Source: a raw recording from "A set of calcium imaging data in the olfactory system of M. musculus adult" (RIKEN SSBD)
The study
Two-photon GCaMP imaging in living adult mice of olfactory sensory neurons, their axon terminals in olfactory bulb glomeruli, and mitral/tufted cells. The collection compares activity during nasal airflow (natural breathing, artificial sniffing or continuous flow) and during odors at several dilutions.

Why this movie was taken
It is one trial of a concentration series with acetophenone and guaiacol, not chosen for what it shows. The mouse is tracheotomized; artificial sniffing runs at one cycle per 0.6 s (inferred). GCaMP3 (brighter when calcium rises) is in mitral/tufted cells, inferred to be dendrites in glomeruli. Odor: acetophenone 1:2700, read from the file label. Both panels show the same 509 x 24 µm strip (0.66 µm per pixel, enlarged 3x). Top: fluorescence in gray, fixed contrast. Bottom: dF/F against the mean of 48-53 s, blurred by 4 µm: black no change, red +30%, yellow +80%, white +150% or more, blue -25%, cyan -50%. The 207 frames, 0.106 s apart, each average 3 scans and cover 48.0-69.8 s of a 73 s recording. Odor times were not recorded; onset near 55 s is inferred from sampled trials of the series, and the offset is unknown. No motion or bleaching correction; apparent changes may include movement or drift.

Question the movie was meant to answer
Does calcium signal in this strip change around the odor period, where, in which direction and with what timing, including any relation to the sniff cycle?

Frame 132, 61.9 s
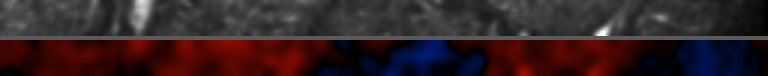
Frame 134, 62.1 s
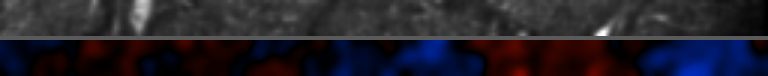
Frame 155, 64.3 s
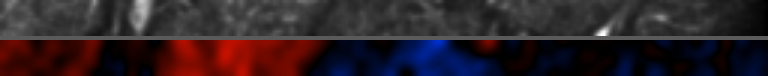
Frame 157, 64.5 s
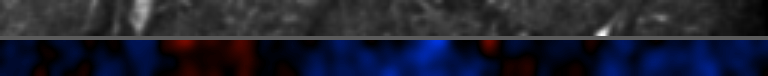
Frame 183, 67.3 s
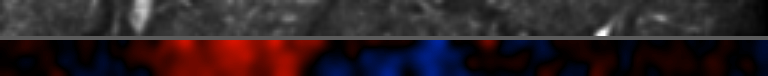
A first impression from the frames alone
Sniff-locked calcium is enhanced for about eight seconds in tissue whose sniff peaks were reduced during odor. Seen in frames: before odor this flank swings about 11-12% per cycle between about -6% and +6%. During odor its peaks are cut to baseline or below. After probable odor loss the first peak is about 12% (61.9 s), then about 20% for many cycles, with troughs at 0-4%, and it is still about 15% at 69.6 s. Both the pulse size and the floor rise. Established: sensory neurons can respond to airflow, and inhibition can rebound. Inference: the build-up over one or two sniffs and the slow fade suggest a gain change (disinhibition, recovery of sensory axons from presynaptic inhibition, or altered airflow drive) more than one rebound burst. The far end shares the rhythm without a comparable gain, so a global airflow increase alone does not fit.

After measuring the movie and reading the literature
One glomerulus follows sniffs more strongly after odor
In one small patch of one mouse's olfactory bulb, the signal that rises and falls with each sniff was weakened during odor and then, in 5 of 5 trials, came back about a quarter to three quarters larger than before odor until the clip ended, but whether the patch truly became more sensitive or its raised baseline merely made each pulse look larger is not settled.

What could not be tested comes first: there is no blank trial, airflow trace, sensory-axon recording, indicator calibration or second mouse. The event is measured; its cause is not.

The patch beside the bright structure follows every artificial sniff. In the main movie it swings 18.7% per cycle before odor, about 10% during, and 26.3% after, with troughs also rising above baseline. Build-up takes about two sniffs and the swing hardly fades before the clip ends. The first reader found a real event, underestimated its size and overstated its fade. It appears in 5 of 5 trials with two odorants, fitted amplitude 1.24 to 1.75 times the start, against 0.97-1.09 between halves of the pre-odor period.

Processing is an unlikely source. Averaging three scans and smoothing act equally before and after; undoing the gamma or not changes ratios little; sideways motion is sub-pixel. The excerpt does hide how long the effect lasts, and depth motion cannot be excluded directly.

Neighbours differ: the left glomerulus stays at 0.84-1.08, the middle falls to 0.33-0.45 in 5 of 5. A whole-nose airflow change alone does not fit. But the patch is not unique: the bright process swings more in three trials and the right edge strongly in one, always with a raised floor.

Two results went against a simple gain reading. First, swing and floor rise together so regularly that a supralinear indicator on a raised floor, with one fitted fraction near 0.16, explains the flank in all five trials; a proportional gain fits as well. Against floor as the only factor, in acetophenone 1:300 during odor the floor was unchanged while swing fell to 0.60. The matched-floor comparison favours gain but has few, overlapping windows. Second, overshoot was larger where suppression was shallower (n=5), and in acetophenone the rhythm began to recover during the odor (3 of 3). That speaks against rebound scaled to the patch's own suppression and leaves room for adaptation or weak residual drive.

I still prefer a local after-effect in the bulb circuit, released inhibition, at about 40%; the separate claim of a sniff-gain change gets about a fifth to a quarter.

Inverted post-odor activity lasting seconds is already reported for mouse mitral/tufted glomerular signals (PMC13066794, opened), and rebound in 4 of 7 inhibited juxtaglomerular neurons (PMC3578271). What remains is the sniff-by-sniff form under fixed sniffing, in one patch of one mouse. The probable source paper could not be read and may already show these traces. Blank trials and sensory-axon imaging would decide most of it.

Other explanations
(b) A raised calcium floor read through supralinear GCaMP3, with the calcium swing itself unchanged: about 35% as main cause of the larger swing (the floor rise would stay real). For: with an assumed Hill coefficient of 2.1 one calcium-dependent fraction of brightness, 0.14-0.17, fits the flank in 5 of 5 trials; other places with raised floors also swing more (bright process 1.42, 1.33, 1.30 at floors +23, +25, +17%; right edge in Gua 1:100 3.43 at +172%). A plain proportional gain fits as well (inference: floor rise divided by fractional swing gain gives 0.34-0.40 in all five), so the two cannot be separated here. Against: in Acp 1:300 during odor the floor is as before odor yet swing is 0.60, so floor alone does not set swing; matched-floor windows give 1.21-1.48 in flank against 0.83-1.19 in left, but these windows overlap, only 2 qualify in two trials, and resting calcium may differ. (a) Stronger airflow or valve mechanics for the whole nose: about 5% as sole cause; left unchanged (0.84-1.08), middle falls (0.33-0.45). (d) Residual weak odor or adaptation of a slow excitatory drive: about 20%. For: swing already recovers late in odor in 3 of 3 acetophenone trials (3.3-6.8, 3.5-6.2, 2.9-6.7), least suppressed trial overshoots most, and the right edge in Gua 1:100 stays excited after odor. Against: little fade, two odorants; in guaiacol recovery during odor is slight. (e) Release of suppression in sensory neurons or terminals: about 20%; not distinguishable. (c) Motion, focus, bleaching: under 5%. Causes (a), (d), (e) and circuit release may combine with (b), so these do not sum to one.

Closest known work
Nearest, PMC13066794 (opened, passages): awake mouse M/T dendrites in glomeruli, OFF responses anticorrelated with ON responses and persisting for seconds, release of odor-evoked inhibition proposed. Same: inversion, signal, duration. Left as possibly new: the after-effect resolved sniff by sniff under fixed artificial sniffing, with larger swing in one patch; not seen in the passages read. PMC3578271 (opened, passages): juxtaglomerular OFF responses, and rebound firing beyond baseline in 4 of 7 odor-inhibited neurons; different cells. PMC3610170 (opened, passages): odor offset can give apparent M/T responses through changed sniffing in awake mice. PMC7378796 (opened, passages): sniff-locking, no post-odor gain found by the words searched. PMC13116878 (abstract only): glomerulus-specific basal activity partly driven by airflow.

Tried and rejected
Overshoot scaled to suppression depth: came out the other way (n=5). Indicator nonlinearity as a minor rival: raised after the one-parameter fit held in 5 of 5. My earlier 'equally silenced neighbour' was too wide: the left glomerulus was deeply suppressed only in the 3 acetophenone trials; in 2 guaiacol trials its mean fell by 1-4% and its swing partly. My 'only this patch enhances' also fails: bright process 1.42, 1.33, 1.30 in 3 trials, right edge 3.43 in Gua 1:100, and right glomerulus 1.5-3.5 from a tiny starting amplitude (null up to 3.4, so unreliable except perhaps Gua 1:100). Carry-over between trials: pre-odor swing 16.8-20.6% in all files, so reset by the next trial (interval unknown). First motion script failed, replaced by; one registration outlier in the bright right process (Gua 1:2700, 2.66 px during odor) treated as brightness change. Acp 1:300 onset time (60.67 s) precedes offset because the flank was already rising. PMC5719977: no match for the offset terms. Last search refused.

